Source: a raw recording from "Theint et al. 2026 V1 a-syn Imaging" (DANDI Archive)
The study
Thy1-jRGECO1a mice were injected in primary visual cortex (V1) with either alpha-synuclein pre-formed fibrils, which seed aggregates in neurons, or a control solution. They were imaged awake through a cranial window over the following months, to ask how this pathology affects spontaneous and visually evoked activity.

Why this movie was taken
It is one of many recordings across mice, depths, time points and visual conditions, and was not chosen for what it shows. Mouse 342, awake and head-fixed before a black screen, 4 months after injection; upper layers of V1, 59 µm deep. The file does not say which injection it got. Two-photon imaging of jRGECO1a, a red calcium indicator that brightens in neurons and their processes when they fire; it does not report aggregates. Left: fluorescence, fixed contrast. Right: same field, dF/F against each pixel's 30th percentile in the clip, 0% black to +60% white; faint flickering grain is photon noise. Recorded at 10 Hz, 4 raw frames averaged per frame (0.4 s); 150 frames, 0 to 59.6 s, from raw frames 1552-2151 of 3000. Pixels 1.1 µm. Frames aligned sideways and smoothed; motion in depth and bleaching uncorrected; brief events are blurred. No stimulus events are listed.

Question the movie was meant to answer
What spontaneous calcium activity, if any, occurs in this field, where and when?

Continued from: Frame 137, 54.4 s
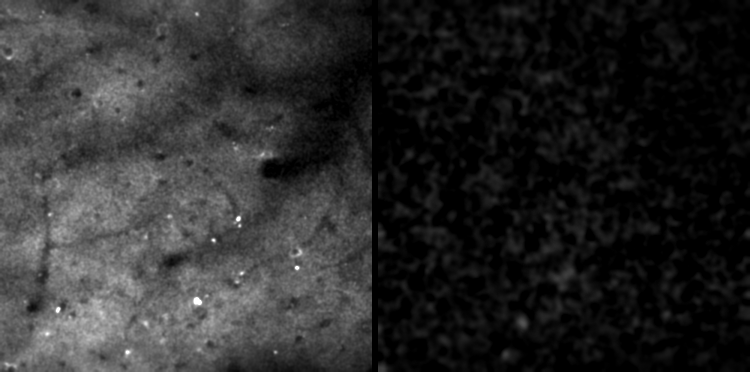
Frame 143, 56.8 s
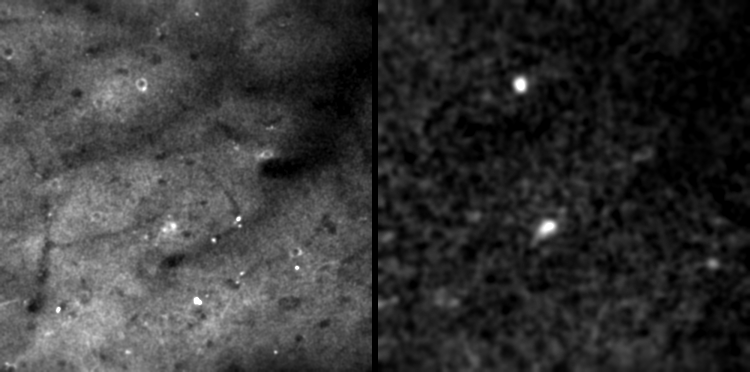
The neuropil starts out quiet, then two widely separated sites brighten strongly and together. The low-field signals are gone by 54.8 s, and weak upper-left and left-side signals come and go from 55.2 to 56.0 s. At 56.4 s the upper-field and elongated mid-field sites jump from baseline in the same frame, and by 56.8 s both are at the top of the dF/F range. This pair, about 160 µm apart, also rose together at 8.4 and 51.6 s, which makes chance unlikely and points to a shared input or to parts of one neuron.

In raw fluorescence the upper site is a bright ring, about 10 µm across, around a spot that is dark at rest. This fits a small cell body filling with calcium around its nucleus, from which jRGECO1a is excluded (PMC4846379), or a process wrapping an unlabelled cell or capillary. The mid-field site resembles a dendritic node with a short tail.

Build-up over two frames fits repeated spikes. Fixed puncta and capillaries keep their contrast, so calcium entry is much likelier than refocusing, while fine lower-left processes and the patch seen at the start brighten too. The diffuse rise of about 6% suggests wider weak activity but does not establish population firing.

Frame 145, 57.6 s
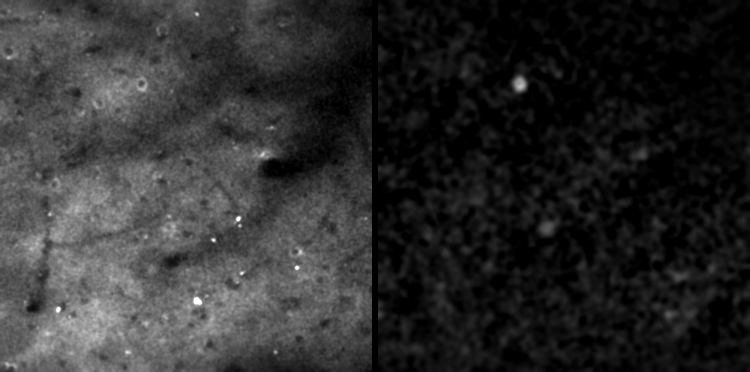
The two bright sites hold their signal until 57.2 s, then both decline, the mid-field one faster. At 57.6 s the upper-field site is clearly dimmer in dF/F, with its ring still distinct in raw fluorescence; the mid-field site has fallen to about a third. Holding at peak for two frames implies continued calcium entry, because the indicator in these mice can halve in 0.11-0.18 s (PMC6181368). The slower fall of the ring would fit a small cell body with more volume to clear, or a little further firing; the faster fall of the mid-field node fits a thinner dendrite.

Capillaries and fixed dark spots look much the same across these frames, so the fall does not need a change of focus, although a small shift at 57.2 s cannot be excluded. Fine processes toward the lower left fade too, as brief calcium loads would, and the diffuse rise returns close to its usual level. The vessel-side site rises weakly at 57.2 s and is fading by 57.6 s, a small calcium load beside two large ones. Several sites were thus active within about a second, without proof of a population-wide event.

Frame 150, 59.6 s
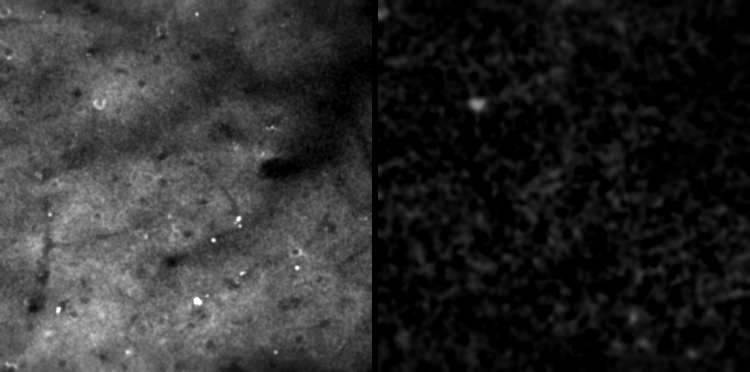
The upper-field structure finishes clearing its calcium, and a neighbouring ring-like structure then brightens. The first declines to a weak signal at 58.0 s and is near baseline by 58.8 s. Its ring fades with it, leaving a dark spot by 59.6 s. This graded fall at a fixed position supports real calcium removal after a burst of spikes, in a small cell body or a process around an unlabelled core.

The neighbour is near baseline at 58.8 s, then shows as a crescent around a dark centre at 59.2 s and holds to 59.6 s. It is the upper-left ring that rose at 15.6, 20.0, 41.2 and 47.2 s, so it has probably loaded with calcium repeatedly; nearby capillaries keep their contrast, which makes refocusing the weaker reading. A low-field signal at 58.0 s is weak and brief.

Over the clip, the activity is sparse and mostly local, with sites that fire repeatedly: low-field, vessel-side, upper-field, bottom-edge, and a branching dendrite at lower right. Some pairs fire together. Weak field-wide rises, the largest at 39.2 s, could be shared drive, but no population-wide event is established, and nothing here reveals which injection the animal received.

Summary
Fine processes fill this outermost cortex, probably apical tuft dendrites and axons of Thy1-expressing neurons. Firing or dendritic events let calcium in and jRGECO1a brightens; pumps then clear it, fast enough in these mice (half-decay 0.11-0.18 s in published lines, PMC6181368) for a brief event to fill one frame. Most of the field stays near baseline while a few sites fire repeatedly. One low-field site flares at 3.2, 12.4, 20.0, 33.2 and 39.2-40.0 s. A vessel-side site peaks at 3.6, 28.8, 32.0 and 42.0 s, a bottom-edge site at 18.0, 20.8, 36.0 and 43.6 s, and a left-border site at 40.8 s. An upper-field ring and an elongated mid-field site rise together at 8.4, 51.6 and, strongest, 56.4-57.2 s. Branching dendrites light up at 23.6 s and, with a long neurite, at 26.4-27.2 and 45.2-46.4 s. Vessels, dark spots and fixed puncta keep their contrast throughout, so depth movement is a weak explanation for these signals, though small shifts are not excluded.

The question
The movie answers it largely. Spontaneous activity occurs as sparse, brief, mostly local calcium signals at recurring sites, and as occasional events along connected dendritic branches. The best evidence is the low-field, vessel-side, bottom-edge and left-border sites and the upper-field ring, which rise at fixed positions while neighbouring structures stay unchanged. The lower-right node and neurite (26.4 and 45.2 s) probably fire in doublets. Some sites are coupled: the upper ring with the elongated mid-field site, and the low-field site with its mid-field neighbour (3.6, 12.4, 33.2 s). Weak field-wide rises, largest at 39.2 s (about 6-10%), could be shared drive, but an illumination change is not excluded and no population-wide event is established. One field from an animal of unknown treatment cannot show an effect of fibrils.

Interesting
1. The upper-field ring and the elongated mid-field site, about 160 µm apart, rise in the same frame three times. They may belong to one neuron's tuft or share an input. I am moderately confident that the coupling is real. A longer recording would test it, and a z-stack or sparse labelling would trace whether they connect.

2. A node, long neurite and short arms fire together at 26.4 and 45.2 s, each followed by a second rise 0.8-1.2 s later, the neurite clearing faster than the node. They are probably one dendritic branch point loaded by spike bursts or dendritic spikes. I have fairly high confidence in calcium entry, less in which event caused it. Simultaneous imaging of the parent cell body and trunk would separate these.

3. Rings about 10 µm across, with dark centres, brighten in the upper field (56.8 s) and upper left (15.6, 41.2, 47.2, 59.2 s). They could be small cell bodies with indicator-free nuclei, processes around unlabelled cells or capillaries, or swollen, possibly abnormal processes. Calcium rises are likely; identity is uncertain. A z-stack, nuclear labelling and later staining of the same tissue for neuronal markers and phosphorylated alpha-synuclein would help.

